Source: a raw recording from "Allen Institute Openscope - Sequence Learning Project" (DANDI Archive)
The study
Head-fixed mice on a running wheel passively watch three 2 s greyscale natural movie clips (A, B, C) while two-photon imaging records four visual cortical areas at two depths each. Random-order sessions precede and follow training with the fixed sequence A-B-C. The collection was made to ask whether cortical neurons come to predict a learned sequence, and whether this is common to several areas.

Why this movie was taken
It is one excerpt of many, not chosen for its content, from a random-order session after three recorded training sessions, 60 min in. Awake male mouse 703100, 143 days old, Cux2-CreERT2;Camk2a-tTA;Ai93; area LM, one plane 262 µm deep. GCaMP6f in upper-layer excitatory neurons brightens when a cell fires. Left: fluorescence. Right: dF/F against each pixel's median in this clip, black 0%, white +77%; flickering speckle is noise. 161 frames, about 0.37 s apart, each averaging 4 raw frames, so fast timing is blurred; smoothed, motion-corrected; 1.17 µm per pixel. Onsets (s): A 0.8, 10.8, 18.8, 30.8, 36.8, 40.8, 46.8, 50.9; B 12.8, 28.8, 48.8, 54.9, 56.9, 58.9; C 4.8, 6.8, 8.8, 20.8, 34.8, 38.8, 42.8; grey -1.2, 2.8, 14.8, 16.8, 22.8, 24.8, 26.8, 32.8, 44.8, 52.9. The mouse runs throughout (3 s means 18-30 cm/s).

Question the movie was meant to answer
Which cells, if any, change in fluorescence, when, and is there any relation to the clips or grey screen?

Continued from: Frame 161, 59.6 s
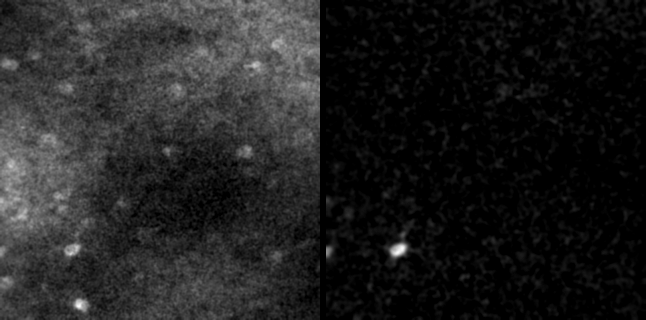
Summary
Upper-layer excitatory neurons in LM combine visual input with spontaneous and running-related drive. Spikes admit calcium, which GCaMP6f reports mainly in somata and, during strong bursts, in dendrites. Large events were sparse, staggered and mostly unrepeated: the brightest resting soma burst as the first C began (4.8 s), a left-side neuron late in the second A (12.7 s), two distant neurons 2.7-3.1 s into grey (17.5-17.9 s), an upper-left neuron around the fourth A onset (31.3 s) and an upper left-edge neuron at 41.3 s. From 48 to 58 s a different left-edge neuron, on the lower left, burst repeatedly (48.8, 51.0, 52.5, 57.0 s), with a right-of-centre neuron at 48.4, 52.5 and 57.0 s. Beneath these, weaker responses repeated with the clips: one small lower-right neuron rose early in every C, and the haze across the plane was higher during clips than grey.

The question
Yes, but mostly in weak signals. The clearest case is the lower-right neuron that rose 13-20% at 0.5-0.8 s into all seven C clips (5.6, 7.4, 9.3, 21.6, 35.4, 39.5, 43.6 s) and not in A, B or grey; shuffling the clip order did not reproduce this. The soma below the notched cell fired 1.2 s into two of seven C clips (6.0, 22.0 s). For B, an upper-left soma rose at 1.0 s in three of the five complete clips (13.8, 29.8, 55.9 s), a second upper-left neuron fired 1.2-1.8 s into the last three complete ones (50.6, 56.6, 58.1 s), and a lower-left neuron rose 0.6-0.8 s into the last three B clips (55.5, 57.7, 59.6 s). A is weaker: the right-of-centre neuron fired 1.6 s in at 38.4, 48.4 and 52.5 s but missed five of eight and fired around a B-to-B change. The haze averaged about 3% higher during clips than grey, probably visually driven axons and dendrites, though small depth shifts and stray screen light could contribute. Strong firing on grey (17.9 s) shows that clips are not required. Except for the C neuron, five to eight presentations leave tuning unproven; random order shows no anticipation.

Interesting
1. The most reliable neuron is one of the weakest, and the strongest bursts are the least tied to clips. Large bursts may reflect passing excitability, while a small steady response carries clip identity. Fairly sure of the C cell, less of the contrast. Test: rank cells by response reliability rather than amplitude across the whole session.

2. The left-edge neuron fires repeated large bursts with dendritic calcium late in the movie (48.8-57.0 s), in A and B alike. This could be a temporary rise in excitability or locomotor drive. Moderately sure of the bursts, unsure of the cause. Test: align its activity with running and pupil size across the session, and repeat with patch recording.

3. The lower-right neuron that bursts on grey stays elevated for about 7 s across A, C and grey (18.6-25.7 s), its dim nucleus having filled. Continued spiking and slow nuclear calcium could both contribute. Fairly sure of the duration, not the mechanism. Test: simultaneous electrophysiology, or a soma-targeted indicator excluded from nuclei.

